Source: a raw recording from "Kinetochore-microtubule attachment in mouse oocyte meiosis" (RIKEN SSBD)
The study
The authors ask how the stability of kinetochore-microtubule attachments is regulated in space and time during meiosis I in mouse oocytes, looking at Aurora B/C kinases, chromosome stretching and the phosphatase PP2A.

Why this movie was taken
It is one of a series of recordings, by folder name, of oocytes expressing a PP2A regulatory subunit, either B55 or B56, fused to three mEGFPs. Here it is B55. It was not chosen for what it shows and may be uneventful. Left: confocal fluorescence, a maximum projection of 17 planes 1.5 µm apart, so depth is lost; green is the B55 fusion, magenta H2B-mCherry (chromosomes). Right: transmitted light, middle plane only. Each panel is 30 µm wide (0.068 µm per original pixel). 57 frames, about 15 min apart, 0 to 839.2 min; 2 are missing and black. The stage at the first frame is not recorded, and no treatment is stated. Images are smoothed, gamma 0.8, with one fixed contrast per channel, so a weak channel may be mostly background; bleaching is uncorrected. Jumps of the whole field are probably the microscope re-centring.

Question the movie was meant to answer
Where is the B55 fusion relative to the chromosomes, and does this change over time?

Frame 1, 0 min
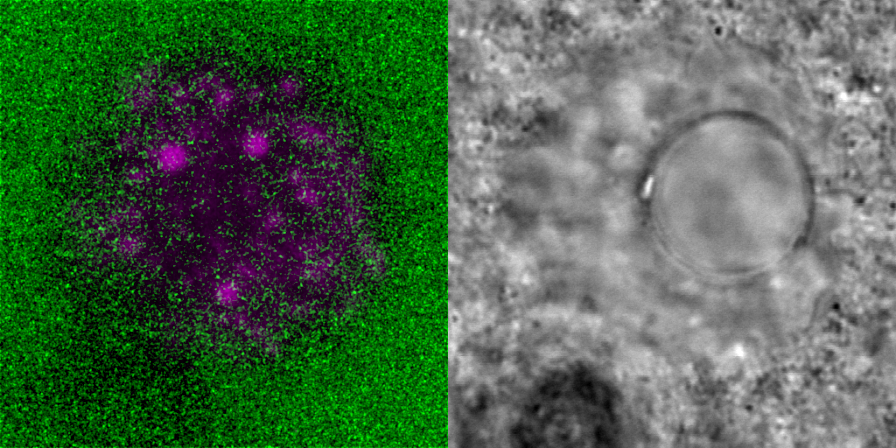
This is a mouse oocyte in prophase I arrest, with its large nucleus, the germinal vesicle, still intact. Normally, rising Cdk1 activity breaks down the nuclear envelope, chromosomes condense, and a spindle assembles over hours. Kinetochores correct faulty microtubule attachments as Aurora B/C destabilises them by phosphorylating their outer proteins, and phosphatases such as PP2A oppose this. PP2A's regulatory subunit determines where it acts: in other work, B56 binds kinetochores through BubR1, whereas B55 is better known for reversing Cdk1 phosphorylation. The experiment asks whether B55 ever gathers at the chromosomes.

For now the B55 fusion is mainly cytoplasmic and largely excluded from the nucleus. The sparse specks over the nucleus could be noise or cytoplasm projected from above and below, so a small nuclear pool cannot be ruled out. H2B-mCherry marks decondensed chromatin with several bright foci, probably chromocentres where pericentromeric heterochromatin clusters; no individual bivalents are resolved. The smooth sphere, about 11 µm across, is the compact nucleolus typical of a grown oocyte, and its persistence supports arrest. A dark body in the cytoplasm coincides with weaker B55 signal, so it probably excludes the protein; it may be an oil droplet left by injection.

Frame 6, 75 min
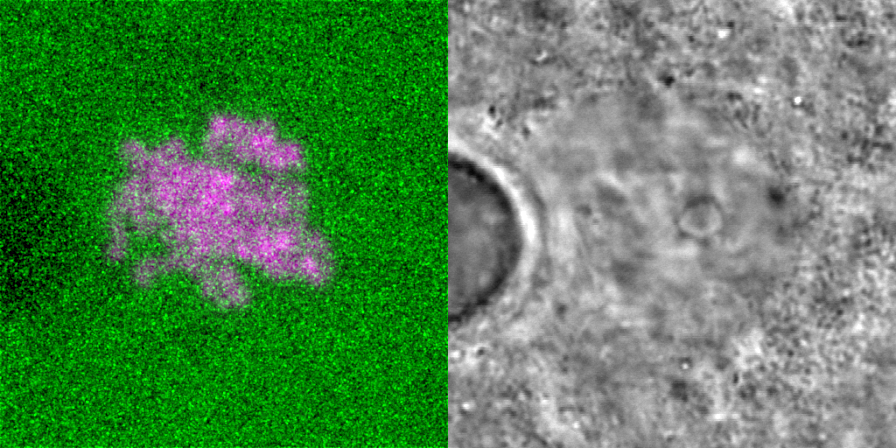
The oocyte has resumed meiosis and undergone germinal vesicle breakdown. The nucleolus and the barrier that excluded the B55 fusion persist through 45 min and are gone by 75 min, so breakdown falls within one 30 min window, with the 60 min frame missing. Cdk1–cyclin B probably drove this switch by phosphorylating lamins, nuclear pores and condensin, while also shutting down and dispersing the nucleolus. The nuclear rim is no longer sharp, but a smooth, granule-poor area still marks the former nucleus, so membrane remnants may persist out of focus. A ring about 3 µm wide could be a nucleolar remnant or a vesicle.

The chromatin has condensed and drawn into a cluster about 15 µm across, with thick arms at its edge; concentrating the histone probably explains much of the brighter H2B-mCherry. In other oocytes, actin and early microtubules help gather chromosomes; neither is labelled here.

With the barrier lost, the B55 fusion has flooded the former nuclear space and surrounds the chromosomes. It shows no kinetochore-like foci, and signal over them could come from cytoplasm above or below. This is access, not evidence of recruitment.

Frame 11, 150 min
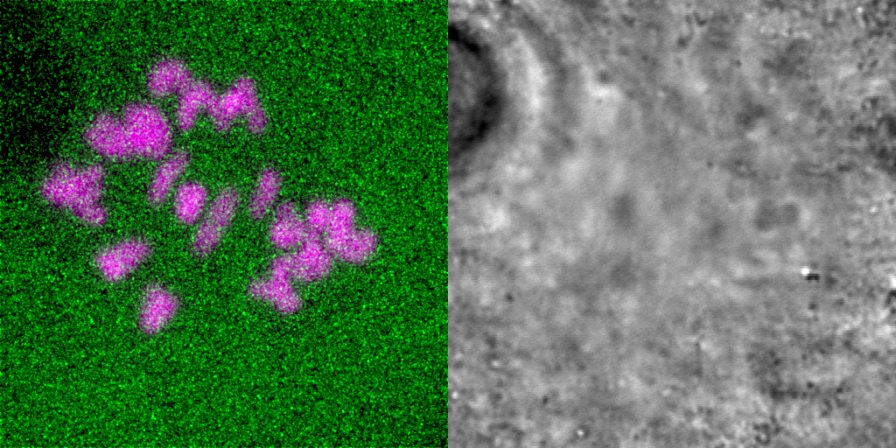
The oocyte has entered early prometaphase I, and its chromosomes have separated into discrete bodies, many of them probably individual bivalents. The mass is still compact at 90 min, loosens by 105, splits into groups by 120, and by 150 spans about 22 µm, with rods and blocks around the periphery and a few inside. Condensin compaction and loss of tangles between bivalents probably resolve them. In other mouse oocytes, microtubules and kinesins push chromosomes outward over a microtubule ball, then into a belt around the forming spindle; this loose arrangement could be an early stage, though projection hides depth. There is no aligned plate yet.

A folded, rounded boundary surrounds the former nuclear space at 90 min; folds remain at 105 and vanish by 120. These are probably nuclear envelope remnants, which outlast the loss of the diffusion barrier, since the B55 fusion already fills the space.

The B55 fusion stays diffuse between the chromosomes, without kinetochore-like foci or a spindle-shaped pattern, so spreading brings no detectable recruitment.

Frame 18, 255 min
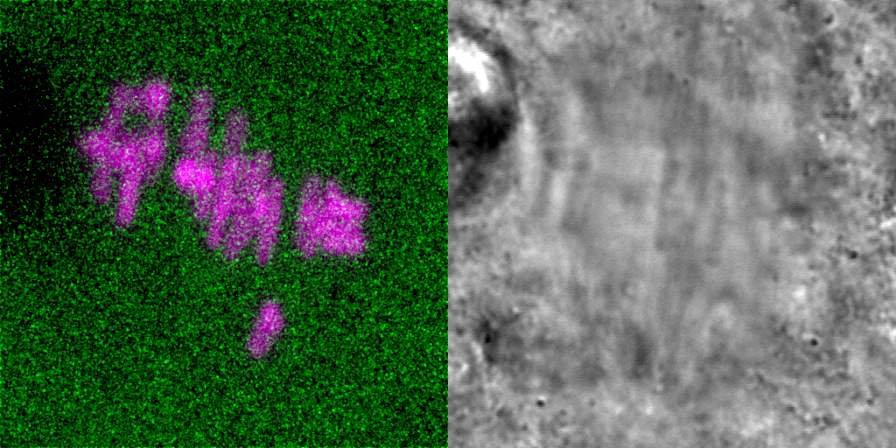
The oocyte has built a bipolar spindle and is in mid-prometaphase I, about three hours after breakdown, with the bivalents pulled into line with it. Through 210 min the bivalents shuffle in variable orientations; by 225 several begin to align, and by 255 most are slender, parallel rods in a ragged, oblique band. Fine striations in a granule-poor zone, faint at 225 min and clear at 255, run along the same axis and are probably microtubule bundles.

The longest rods reach roughly 6 µm, suggesting that homologous kinetochores are being pulled toward opposite poles while chiasmata hold them together, although rotation into the image plane could also lengthen them. One bivalent lies several micrometres poleward of the band, so congression is incomplete; its attachment state cannot be seen.

The B55 fusion remains diffuse, with no kinetochore foci or spindle enrichment, even as apparent tension develops. Its overall dimming could be bleaching rather than protein loss.

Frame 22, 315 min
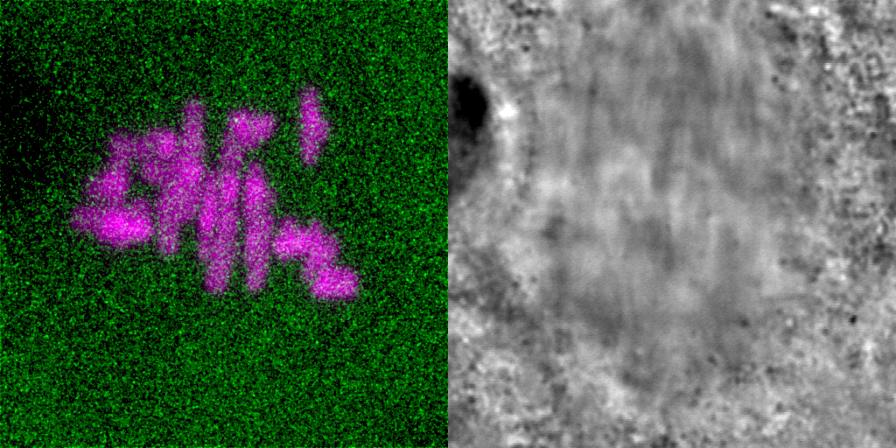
Congression continues but is still incomplete about four hours after breakdown, with bivalents moving in both directions along the spindle axis. The stray bivalent near one pole probably rejoined the band: by 270 min a slender rod reaches its edge from that side, and by 300 no outlier remains there. Meanwhile another bivalent shifted out of the band's end from 270 min, and by 300 it stands isolated toward the opposite pole, where it remains. Kinetochores probably gain, lose and rebalance microtubules, consistent with Aurora B/C-driven correction, but unequal pulling or chromosome-arm forces could do the same.

Several central rods now span about 8 µm, suggesting stronger stretching, although overlapping bivalents could exaggerate this. Other bivalents lie across the axis or look compact, so orientation varies, within a spindle zone that still shows axial striations.

The B55 fusion stays dim and diffuse, with no persistent foci on aligned or displaced bivalents; bright specks there look like noise.

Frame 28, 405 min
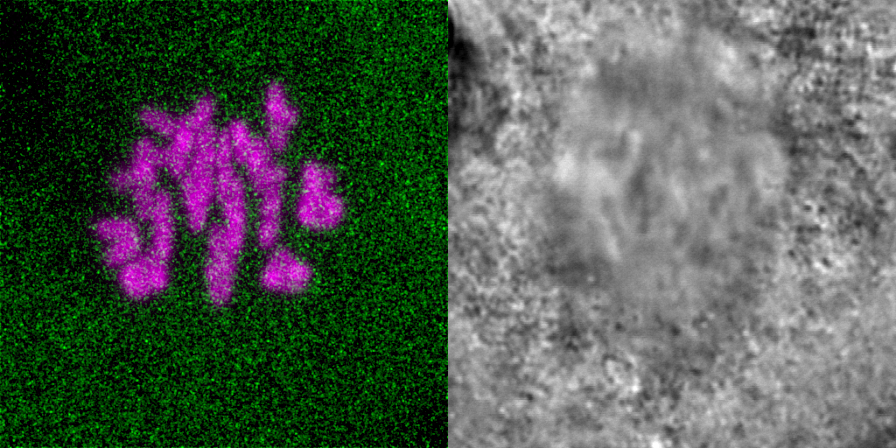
The oocyte remains in prometaphase I more than five hours after breakdown: its bivalents nearly gathered into a band, then spread again. At 330 min a compact bivalent stood off the band beside the earlier outlier. Both probably rejoined by 345, and by 360 the group spanned only about 11 µm along the spindle axis. By 375 a rod lay detached toward the opposite pole and another projected from the other side; the first appeared back by 390, but by 405 the group again spanned about 15 µm while narrowing sideways.

Recovery of displaced bivalents fits continuing attachment turnover, but the spreading need not mean failed alignment. Axial striations fade at 390–405 and the spindle zone looks rounder, so the spindle may be tilting, making projection spread a band. No two separating chromosome sets indicate anaphase.

The B55 fusion stays dim and diffuse, without persistent kinetochore foci, even around displaced bivalents; this weak signal cannot exclude a small bound pool.

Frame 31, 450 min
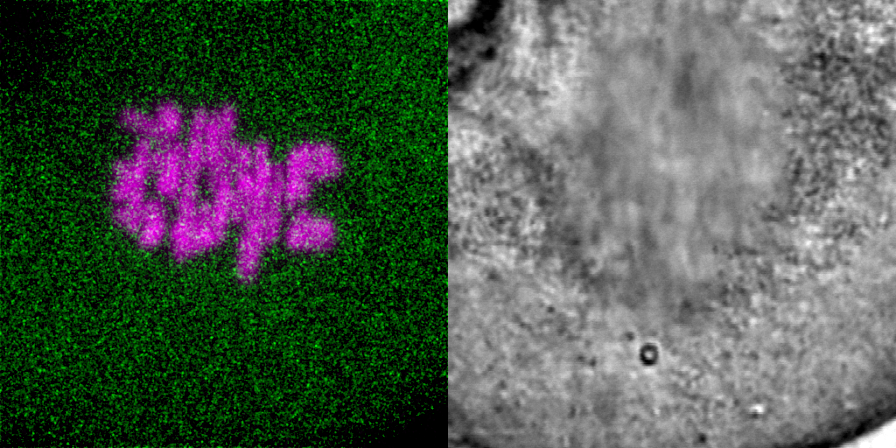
The oocyte is still in prometaphase I, about six and a half hours after breakdown, and its bivalents are gathering again. They stay spread over about 15 µm along the spindle axis at 420 min, then draw in to about 13 µm by 435 and 12 µm by 450. Individual bivalents rejoin the group: the one separated at its upper edge at 405 merges by 420, and those lagging near the lower side draw into the band by 450. A rod still projects poleward, and compact bivalents remain at the flank, so alignment is incomplete.

Axial striations are clearer again by 435, supporting my suspicion that tilt exaggerated the earlier spread; probably both reorientation and congression contribute. More of the oocyte edge is now in view, about 19–20 µm from the group's centre. A corner of that edge had already shown at 105–120 min and at 420 at only slightly greater distance, so the spindle has moved little toward the cortex, if at all. Chromatin remains one group, so anaphase has not begun.

The B55 fusion stays diffuse, with no kinetochore foci or spindle enrichment as the bivalents regroup.

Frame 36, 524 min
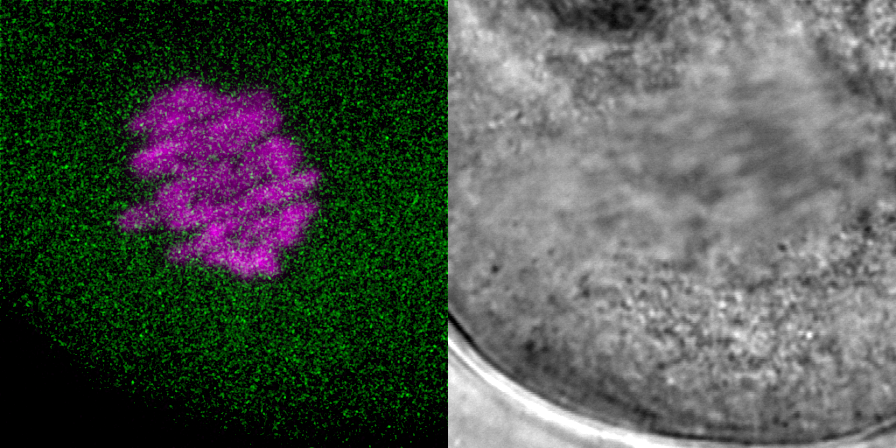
The oocyte is still in prometaphase I, or close to metaphase I, about seven and a half hours after breakdown, and more bivalents now share one orientation. At 465 min a compact bivalent stands detached at the group's flank; it rejoins by 480, though other compact bodies project until 510. By 524 most bivalents are parallel rods along the spindle striations, as expected if more homologous pairs are bioriented and under tension. Tilt into the image plane may contribute, and one rod still projects poleward.

The spindle axis swings progressively by roughly 65–70°. The droplet-like body and nearest cortex shift around it in the same sense, so the whole oocyte probably rolled, at least in part. The chromosomes now lie about 17 µm from the nearest visible cortex, against about 20 µm at 450, compatible with early migration but not proof of it. The chromatin remains one group, without anaphase separation.

The B55 fusion stays diffuse, so better alignment brings no detectable kinetochore or spindle recruitment.

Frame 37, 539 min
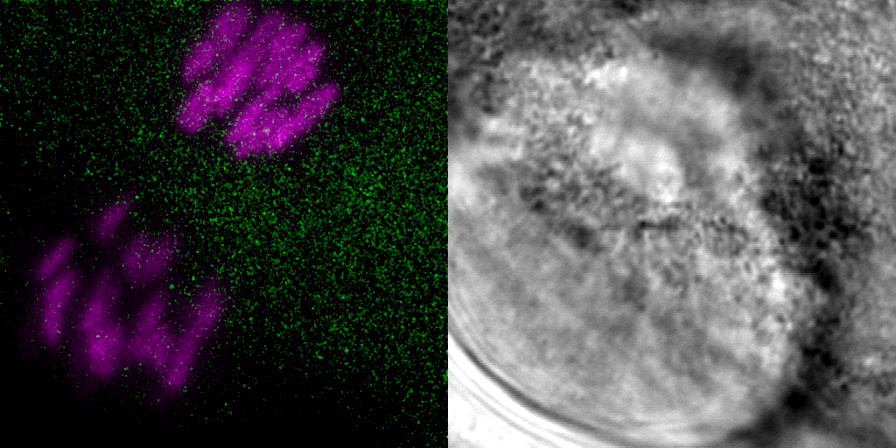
The oocyte has entered anaphase I, about eight hours after breakdown: between 524 and 539 min its homologous chromosomes parted into two sets, now with centres roughly 18 µm apart. APC/C probably triggered securin and cyclin B destruction, freeing separase to cleave Rec8 cohesin along the arms and release the chiasmata. Nearly all chromosomes are parallel rods along the separation axis, as expected if kinetochores lead and arms trail. The set farther from the cortex is compact; the cortical set is looser, with a few chromosomes slightly behind, but no chromatin bridges the gap. The oocyte was therefore at or near metaphase I at 524 min.

The cortical set lies in a smooth, rounded lobe about 20 µm wide, now sharply bounded from the granular cytoplasm beside it. In other mouse oocytes the anaphase spindle is driven into the cortex and makes it protrude [PMC6168559], so this is probably the first polar body starting to form; separation from the oocyte is not shown.

The B55 fusion dims across the whole field, most in the lobe, and the cortical set's H2B-mCherry is weak too, so a deeper or shifted view is likelier than protein loss. No kinetochore or midzone enrichment appears. B55 could still act from the cytoplasm: in sea star oocytes PP2A-B55 is reactivated at this transition [PMC8370769].

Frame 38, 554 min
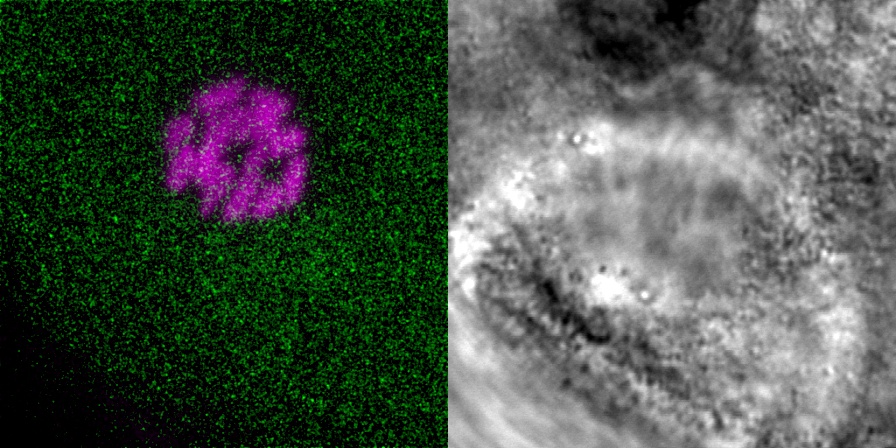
The oocyte is probably in late anaphase or telophase I, with one homologue set in view. Its chromosomes have gone from parallel rods to a tight rosette about 9–10 µm across, with small central gaps. Microtubules converging on a pole could pack kinetochores inward and leave arms radiating, but a rod-bearing set seen end-on would look much the same. Because cytoplasm and cortex also look rearranged, the oocyte or its spindle probably turned, in addition to any field re-centring.

The partner set has not vanished biologically: it probably lies beyond the field or stack, perhaps in a forming polar body, and a very faint H2B-mCherry trace at the cortical edge, about 20 µm away, may belong to it. A rounded outline still borders the zone next to the cortex, and a dark crease now runs through it between the chromosomes and the cell edge. This could be a cleavage furrow seen obliquely, though the cut itself is not resolved. The compact, bright set, with cytoplasm around it, is probably the one the oocyte retains; the granule-poor zone beside it may be spindle remnant.

The B55 fusion fills the surrounding cytoplasm without concentrating on the chromosomes. Its stronger appearance probably reflects thicker or shallower cytoplasm in view, not recruitment or synthesis.

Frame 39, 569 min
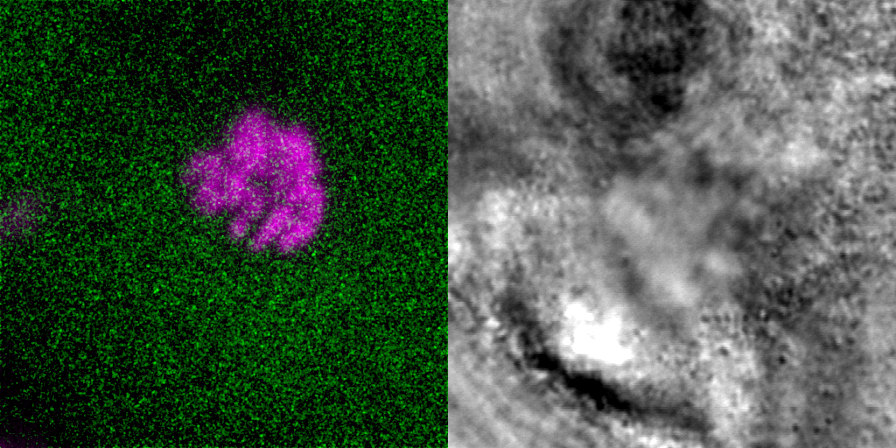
The oocyte is about 30–45 min past anaphase onset and is probably passing from telophase I toward meiosis II, with its chromosomes still condensed. The retained set has loosened from a closed rosette into an uneven, horseshoe-like cluster, still about 9–10 µm across, with short rods resolving along one side. Tilting of a ring-shaped set could look the same, but chromosomes may also be rearranging as microtubules reorganise. Mouse oocytes normally skip nuclear reformation here, because Cdk1 activity recovers quickly, and no nucleus is seen.

A faint, blurred H2B-mCherry patch now lies about 16 µm away at the field edge, and a fainter trace lies near the cell margin. Either may belong to the partner set, probably out of focus or partly outside the stack. The crease near the cortex has become darker and sharper, which fits a furrow deepening but also a change of focus, so polar body separation stays unproven. The granule-poor zone has shrunk and lost its former outline, which fits spindle disassembly or further turning of the oocyte.

The B55 fusion remains diffuse, without chromosome or midzone enrichment, through this exit from meiosis I.

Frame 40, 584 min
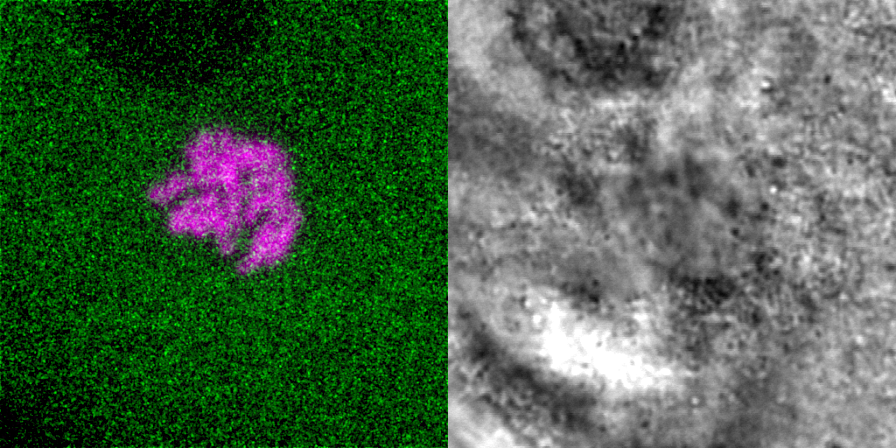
The oocyte is probably in the transition from meiosis I to meiosis II, its retained chromosomes still condensed and rearranging rather than decondensing. The set remains about 10 µm across, but its horseshoe shape and central gap have given way to an irregular cluster, with short rods projecting from one side and narrow gaps between them. Microtubules reorganising around the chromosomes could shift them this way, although turning of a partly open ring would look similar. No nucleus has formed, as expected if Cdk1 activity recovers quickly, and no bipolar spindle or metaphase II plate is evident.

Granular cytoplasm now occupies much of the smoother zone beside the chromosomes, which fits further spindle disassembly or a changed focal plane. The blurred H2B-mCherry patch has left view; the retained set's sideways shift of about 2 µm could account for that. Polar body extrusion remains unconfirmed.

The B55 fusion has brightened by about 40% since 569 min but stays diffuse around the chromosomes, without foci. H2B-mCherry brightens too, though less, so a shallower view probably contributes more than new protein. The deeper gap in B55 coincides with the droplet-like body, again suggesting exclusion.

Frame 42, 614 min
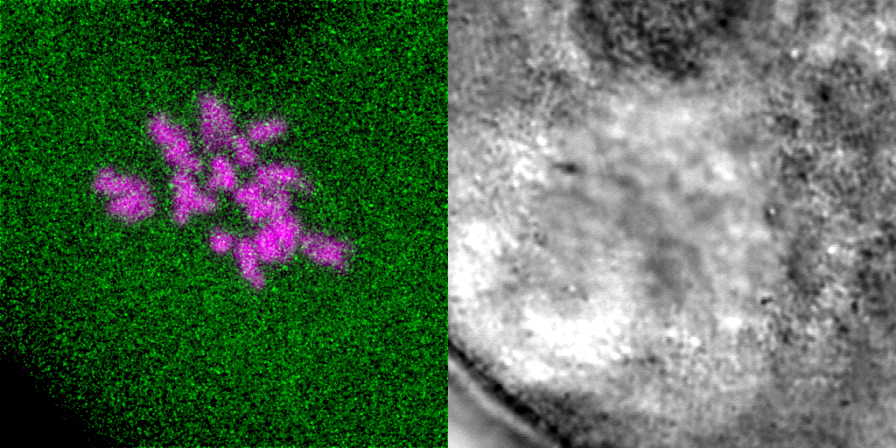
The oocyte has probably entered prometaphase II, about 75–90 min after anaphase I onset: its retained chromosomes have dispersed without an intervening nucleus. The cluster stays near 11 µm across at 599 min, with small bodies loosening on one side, then opens to about 17 µm by 614 as separate rods and blocks. These are probably dyads, sister chromatids still held at their centromeres by shugoshin–PP2A-protected cohesin, although overlap prevents a count or proof that sisters remain joined. The oocyte's turning could change the outline, but the new gaps suggest real spreading.

A mottled granule-poor zone surrounds the chromosomes at 599 min and broadens to roughly 14–17 µm by 614. New microtubules excluding organelles and pushing chromosomes apart would explain both changes, though no bipolar axis or plate is visible. Polar body extrusion remains unconfirmed.

The B55 fusion stays diffuse between the dispersed chromosomes, without persistent foci, much as after germinal vesicle breakdown.

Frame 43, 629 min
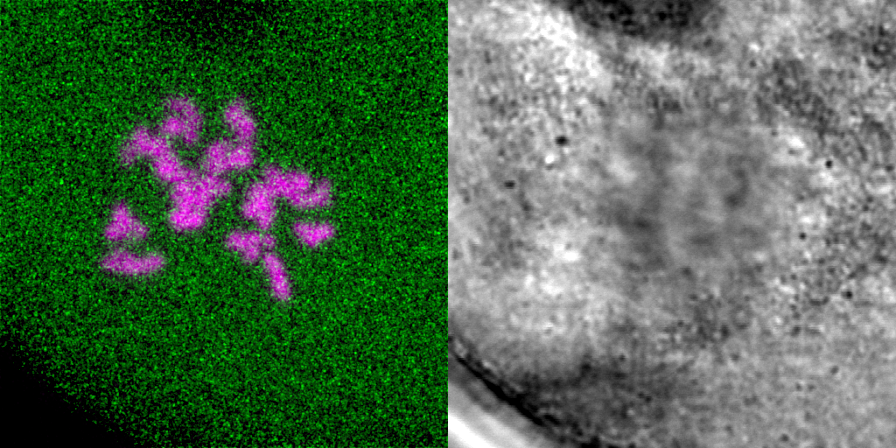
The oocyte remains in what is probably prometaphase II, its chromosomes reshuffling without yet aligning. They occupy much the same area as at 614 min, about 15–16 µm across, so the outward spreading has paused or slowed. Their arrangement has changed, though: a narrow cleft now runs between a larger clump and a smaller group, and rods point in many directions. Uncoordinated pushing and pulling by new microtubules probably moves them, although turning of the oocyte could contribute. The cleft is only a micrometre or two wide and the groups are uneven, so this is not anaphase.

On one flank, two small bodies lie where a single thicker one stood at 614 min. They are more likely overlapping dyads that moved apart than sister chromatids separating.

A smoother, mottled zone still underlies much of the group, but its margin is less distinct and no striations or poles appear, so a bipolar spindle remains unproven.

The B55 fusion stays diffuse, filling the cleft without collecting on the chromosomes.

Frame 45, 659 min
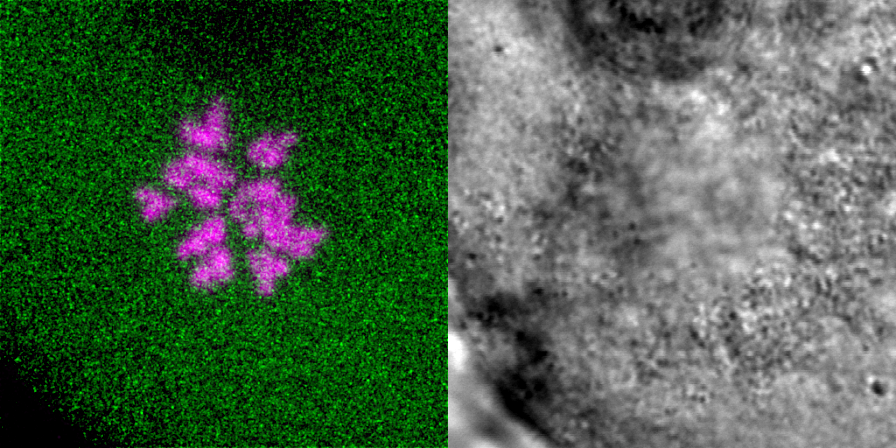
The oocyte remains in what is probably prometaphase II, with its chromosomes now drawing modestly inward. Their span in one direction falls from about 15–16 µm to 14 by 644 min and 13 by 659, while the perpendicular span stays near 13 µm. The two small bodies isolated on one flank at 629 min come close to the main group by 644, and many separate rods have become compact, overlapping blocks by 659. A developing spindle could be pulling dyads toward its middle, but tilting would foreshorten rods and narrow the group too. Changes around the droplet-like body and cortex make some turning or focal shift likely.

A gap still runs through the group and one small body lies apart, so no plate has formed. The granule-poor zone beneath shows faint streaks at 659 min, possibly microtubule bundles, but without clear poles they do not establish a bipolar spindle.

The B55 fusion stays diffuse, with no persistent foci as the chromosomes regroup.

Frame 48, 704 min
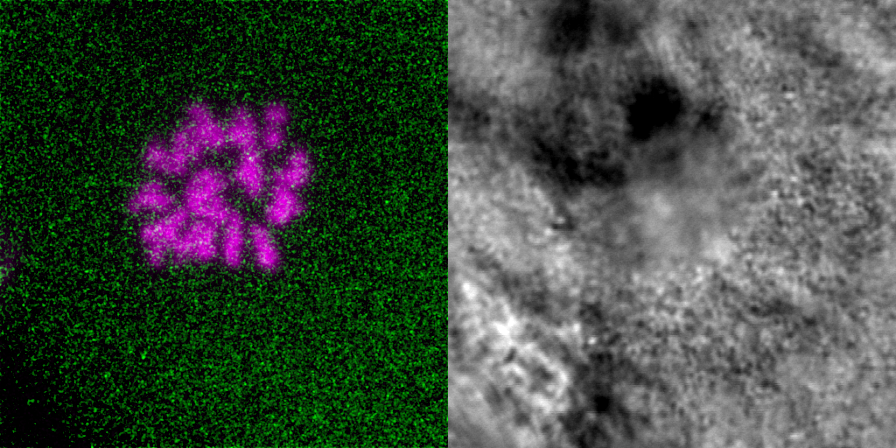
The oocyte is probably approaching metaphase II, its chromosomes changing from uneven clumps into a compact, more regular array. The gap present at 659 min closes by 674, the isolated body joins the group, and by 689 about 20 bodies, roughly the expected number of dyads, fill a rounded patch near 12 µm across. By 704 min they remain in this disc, with short rods and narrow gaps inside. A metaphase II plate viewed down the spindle axis would look like this, and the rounded granule-poor zone beneath fits an end-on spindle. Without a side view, though, neither alignment nor bipolarity is certain.

The droplet-like body and cortex look markedly different at 704 min, so the oocyte turned or focus shifted. A notch in the cell edge leads to a textured body beside the cortex, and a faint H2B-mCherry trace reappears next to it at the field edge. Together they make a polar body holding the partner set probable, though not proven.

The B55 fusion stays diffuse, without chromosomal foci. It dims by about 40% between 689 and 704 min while H2B-mCherry barely changes; a shifted image stack is likelier than such rapid protein loss, but the cause is not shown.

